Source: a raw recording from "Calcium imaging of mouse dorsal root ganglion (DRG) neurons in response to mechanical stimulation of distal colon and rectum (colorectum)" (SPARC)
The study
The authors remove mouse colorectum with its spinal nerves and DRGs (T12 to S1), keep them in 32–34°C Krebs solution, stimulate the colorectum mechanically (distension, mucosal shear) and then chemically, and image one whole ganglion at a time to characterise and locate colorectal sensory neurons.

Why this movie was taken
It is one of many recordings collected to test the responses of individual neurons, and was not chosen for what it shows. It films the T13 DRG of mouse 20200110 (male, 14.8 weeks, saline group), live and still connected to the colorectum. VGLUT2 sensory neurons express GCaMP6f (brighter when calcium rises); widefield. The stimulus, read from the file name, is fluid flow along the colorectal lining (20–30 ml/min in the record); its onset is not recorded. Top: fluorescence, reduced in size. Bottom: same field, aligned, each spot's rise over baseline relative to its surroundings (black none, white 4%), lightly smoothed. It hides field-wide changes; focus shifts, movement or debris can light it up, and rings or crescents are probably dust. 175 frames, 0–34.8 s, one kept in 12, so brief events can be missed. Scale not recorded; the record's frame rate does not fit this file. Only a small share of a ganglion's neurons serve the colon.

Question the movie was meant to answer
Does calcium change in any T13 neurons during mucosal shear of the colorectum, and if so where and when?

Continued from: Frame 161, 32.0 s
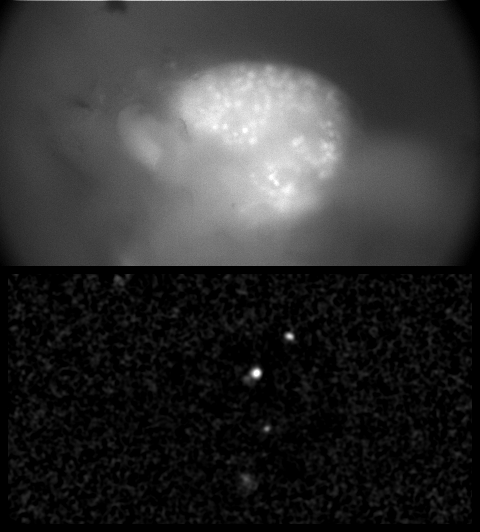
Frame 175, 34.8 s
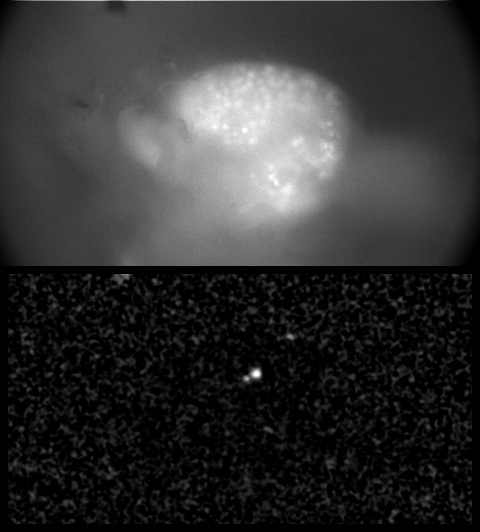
Another clear neuron, immediately beside the long-active one in the upper soma field, has probably fired a short run of spikes. The shoulder left open at 32.0 s resolves into its own rounded spot by 32.8 s, peaks around 33.8 s at almost 4% above its surroundings, and dims in place by 34.4 s. Its neighbour's signal stays high at about 6% throughout, with no matching rise, so displacement or stray light from that cell explains it poorly. That neighbour's calcium has now been raised for over eighteen seconds.

The rim neuron stays active until about 33.8 s, then its calcium falls, leaving a weaker spot at 34.8 s. The lower-cluster neuron declines gradually but is still raised by about 2% at the end, though the last map is grainier, making faint signals less certain. These declines could mean adaptation, fading spontaneous bursts, chance or drift. All of this follows the end of the rocking by more than six seconds, so if that rocking marked the flow, the firing is not tightly bound to it.

The movie therefore supports calcium rises in a few scattered T13 neurons, recurring from about 5 s and strongest after 16 s, but without a flow onset it cannot assign them to shear.

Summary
T13 sensory neurons whose mechanosensitive endings lie in the colorectum should turn flow along its lining into spikes; spikes reaching the soma open voltage-gated calcium channels, and GCaMP6f reports the calcium until it is cleared. A neuron beside the right-hand cluster probably fired in three episodes: briefly at 4.6–6.5 s, from about 9–10 s until it faded over 13–16 s, and from about 19.5 to 30.5 s. Its neighbour joined once, peaking at 10.8 s. A neuron at the lower cluster's edge was raised at 9.6–12.5 s, about 15.6–22 s and from 25 s to the end. From 16.2 s a neuron in the upper soma field climbed, with a dip near 22 s, to about 7% above its surroundings by 27 s and stayed high, probably through repeated spiking. A rim neuron was active from 23.4 s, fluctuating and then falling after 33.8 s. A neighbour of the upper-field neuron rose around 32 s, peaked near 33.8 s and was dimming at the end. Most visible neurons stayed quiet. The preparation rocked rhythmically from about 5.6 to 25.6 s and then abruptly settled, while the neurons carried on. Durations depend on the assigned clock.

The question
The movie answers this partly. Calcium very probably changes in about six scattered T13 neurons: the upper-field neuron is absent at 14.2 s, bright and compact at 21.4 s and still bright at 34.8 s, when the rim neuron and the adjacent neighbour also show. The recurring neuron is best seen at 11–13 s and 26–28 s. Fixed positions, independent time courses, rises larger than elsewhere in the ganglion (never above 1% at sites picked at random) and persistence after the rocking stopped argue against movement, although slow focus drift could contribute to the weaker signals. The movie cannot show that shear caused the activity, because flow onset is unknown. A recording of this same field during probable distension shows the rim neuron firing in bursts there too, whereas the other cells named here stay near baseline and different ones light up. The rim neuron is therefore not selective for shear, or is spontaneously active. Quiet in most cells before 9 s does not establish a pre-flow baseline.

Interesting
First, one neuron's calcium stayed raised for over 18 s while others recurred or fluctuated. In other work, mucosal afferents are usually silent at rest, answer light stroking with a brief burst, and make up only about 4% of mechanosensitive afferents in the mouse splanchnic supply, whose somata lie in thoracolumbar ganglia (PMC6288476). A long plateau is not the expected mucosal response, so another afferent class or ongoing spontaneous firing deserves equal weight. I am confident of the difference in duration, not the cause. Repeated timed flow on/off trials, then severing the colonic nerve supply, would test it.

Second, active neurons twice appeared side by side, starting almost together in one pair and about 16 s apart in the other. Chance is plausible. Coupling through satellite glia is a low-confidence alternative: dye coupling of neurons to the glia around neighbouring neurons was absent in 3-month-old mice and appeared only with age (PMC9916822), and this mouse was 14.8 weeks old and uninflamed. Mapping more responders against shuffled positions, then blocking gap junctions, would test it.

Third, the tissue and the ganglion rocked for about 20 s, with a cycle of about 1 s shortening to about 0.7 s. In two probable-distension recordings of this ganglion it shifted in steps lasting seconds instead, so gut stimuli may be transmitted along the nerves, and the rocking may mark the flow period. That is a guess: another shear recording of this ganglion shows no comparable rocking, and the period may be aliased. If it is right, activity began near the start of flow and outlasted it by at least nine seconds. Full-rate imaging with recorded flow pressure, comparing pulsed and smooth flow, would show whether calcium follows the pulses.

